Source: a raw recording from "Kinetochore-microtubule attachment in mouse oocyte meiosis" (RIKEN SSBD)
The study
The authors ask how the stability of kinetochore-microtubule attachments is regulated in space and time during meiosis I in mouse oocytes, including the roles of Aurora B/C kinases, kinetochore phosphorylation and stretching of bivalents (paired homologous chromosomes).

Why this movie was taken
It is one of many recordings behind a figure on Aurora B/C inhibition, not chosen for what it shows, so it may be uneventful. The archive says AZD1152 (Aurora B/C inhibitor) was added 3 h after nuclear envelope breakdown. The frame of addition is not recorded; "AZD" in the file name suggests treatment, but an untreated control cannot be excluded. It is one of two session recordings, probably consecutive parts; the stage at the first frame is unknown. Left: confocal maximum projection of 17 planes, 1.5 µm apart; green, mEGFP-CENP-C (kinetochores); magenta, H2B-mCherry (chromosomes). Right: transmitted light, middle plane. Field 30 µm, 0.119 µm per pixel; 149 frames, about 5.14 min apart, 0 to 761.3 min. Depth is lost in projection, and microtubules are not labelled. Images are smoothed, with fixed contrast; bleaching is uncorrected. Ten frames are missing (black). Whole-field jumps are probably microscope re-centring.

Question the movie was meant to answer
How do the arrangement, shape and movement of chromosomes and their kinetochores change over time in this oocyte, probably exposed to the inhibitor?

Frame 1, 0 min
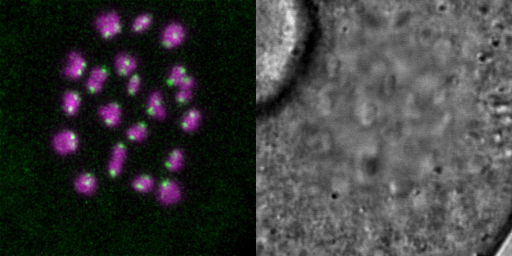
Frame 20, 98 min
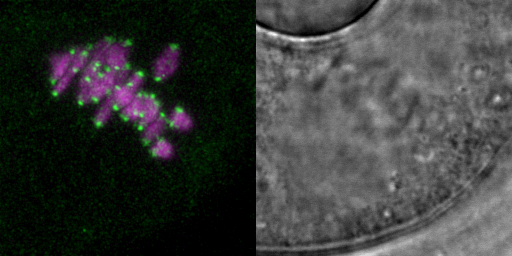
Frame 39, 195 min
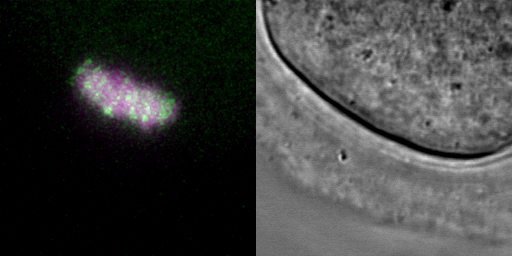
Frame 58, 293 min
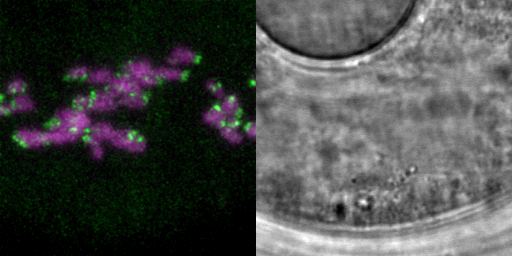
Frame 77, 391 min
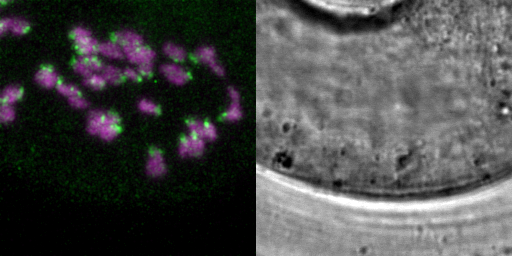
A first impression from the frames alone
Anaphase I starts, stays bridged by chromatin, then reverses into one mass as the polar-body bulge disappears. From about 149 min kinetochores lead groups toward both poles. By 170 min the array is bent and waisted, with H2B continuous through the waist near the cortex, and one half appears to lie in the bulge. By 195 min a single rod-shaped mass lies beneath a smooth cortex. The recoil implies that chromatin or cohesin links outlasted the spindle's pull, or that the midzone or furrow collapsed and let the halves come back together. It is known that Aurora B supports cytokinesis, and polar-body retraction fits its inhibition. Which failed first, linkage or cytokinesis, is not explained, and treatment is unconfirmed.

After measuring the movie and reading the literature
Egg starts to divide, then undoes it
In one of three mouse egg cells filmed through this step, the cell began pushing half its chromosomes into a small bud, some chromosomes stayed in the middle, the bud melted back and all the chromosomes regathered, and many were later seen as single, unpaired chromosomes in one undivided cell.

In one of three oocytes filmed through anaphase I, division began and was undone. Kinetochores spread from 9.7 um at 139 min to 21.1 um at 159 min, then fell back to 11.2 um by 180 min. A cortical bulge rose at 149 min, overlapped the cortex-side chromosomes, and was gone by about 190 min. H2B looked continuous throughout: its weakest point stayed at 90 or more over background 1-2, while two sister oocytes fell to 4-19. Sister L4 was also bridged for one frame. A maximum projection can make overlapping chromosomes look joined, so a physical link is not proved; it cannot make the bulge vanish. Summed H2B was roughly kept.

Two details change the reader's account. The waist was not a thread but a block of chromosomes with kinetochores at both ends. And chromosomes were not lastingly tied as homologous pairs. My first evidence, rising counts, fails: unseparated bivalents in sister oocytes give overlapping H2B counts, and L4 kinetochore counts do not rise at separation. Isolated bodies give a better test. Before anaphase, two kinetochores sat 2.81 um apart, at 0.81 of body length, on bodies holding 5.7% of the H2B. Later they sat 0.84-1.02 um apart, usually at one end, on bodies holding 2.9-3.6%. That is the form of separated homologues, each with paired sister kinetochores. Clean bodies were a subset, known dyads gave no usable control, and some lasting pairs are possible. When separation finished is unknown.

Aurora B/C inhibition is the simplest cause. Oocytes lacking both activities are reported to start polar-body extrusion, fail cytokinesis and retract, compared there with AZD1152 (PMC3937256; reviews). This cell divided earliest of the three, and L1 suggests that recording 2 starts about 3 h after envelope breakdown, the archive's time of addition. Both are inference.

Against it, two of three oocytes with the same archive label formed polar bodies. They may be controls or show incomplete penetrance, or this cell may have failed by chance or light damage. Treatment, tubulin, actin, cohesin and depth could not be tested. It cannot be said whether laggards obstructed the furrow or a weak midzone let the ends collapse.

The source abstract does not mention retraction, and the full paper was unavailable; a citing paper confirms drug addition at 3 h. The outcome is already known. What is left is a finely timed description of recoil in a single cell, so interest is low.

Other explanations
1) Laggards or temporary links obstruct the furrow and draw the ends back (about 35% as a contributor; overlaps the main explanation). For: continuity 149-185 min, middle block. Against: L4 was bridged for one frame and resolved; later dyad-like bodies.
2) Permanent cohesin links on all bivalents (about 5%). Against: a check, kinetochore pairs move from opposite ends to one end and H2B share roughly halves. Not excluded for a minority: clean bodies after recoil with 3-4 or more kinetochore spots exist (117 of 236 and 107 of 240; touching bodies, split sister kinetochores or bivalents).
3) Light damage or spontaneous cytokinesis failure in an untreated cell (about 25%). For: n=1, no label. Against: two same-session oocytes divided; the cell's chromosomes stay condensed and mobile for 9 h.
4) Polar body out of focus or field (under 5%). Against: H2B roughly kept, bulge flattens over consecutive frames.
5) Re-centring, splice or projection artefact for the whole event (under 3%). Lengths are within-frame and no black frame falls in 25-49. Projection could create the apparent bridge, but not the bulge's loss.

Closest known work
PMC3937256 (opened; Movie S4 not seen) is nearest: live mouse oocytes with AURKB and AURKC both disabled begin polar-body extrusion, fail cytokinesis and retract it, compared there with AZD1152; univalents are found afterwards. Differs: dominant-negative from the start, 20-min frames, no kinetochore marker in that movie, no recoil measurement found in the passages read. Left as new: only a 5-min kinetochore description of the recoil, in one cell.
PMC4542505 (opened): review, AURKC-DN oocytes retract polar bodies.
PMC4534787 (opened): review, premature segregation, MI cytokinesis failure, polyploid oocytes, partly with ZM447439 and AZD1152.
PMC3878103 (opened): MKlp2 inhibitor blocks polar-body extrusion; no retraction in passages read.
PMC7363986 (opened): describes the source experiment.
Not in the open collection: PMC2995614, PMC2903670, PMC3187553, PMC2903667, PMC2408935.

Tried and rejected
H2B peak and CENP-C counts, used in my first draft as proof of homologue separation, are withdrawn. Peaks rise from 18-25 to 22-45 after frame 60, but L4 gives 27, 33 and 36 and L10 30 peaks with intact bivalents, so the ranges overlap. Low-threshold CENP-C spots rise from 58-67 to 78-118 here and 54 to 79 in L10, but stay at 54 in L4 when its homologues separate, and drop to 33-47 in L10 metaphase II. The body-by-body test replaces them.
Strict CENP-C count dips to 28 in the compact mass through overlap; not used there. Unnormalised H2B per body was inconclusive because brightness rises late. In a check, L10 before anaphase gives a separation/length of only 0.49 (n=125; bivalents seen partly end-on), so spacing alone is view-dependent; its H2B share, 5.6%, is still that of bivalents.

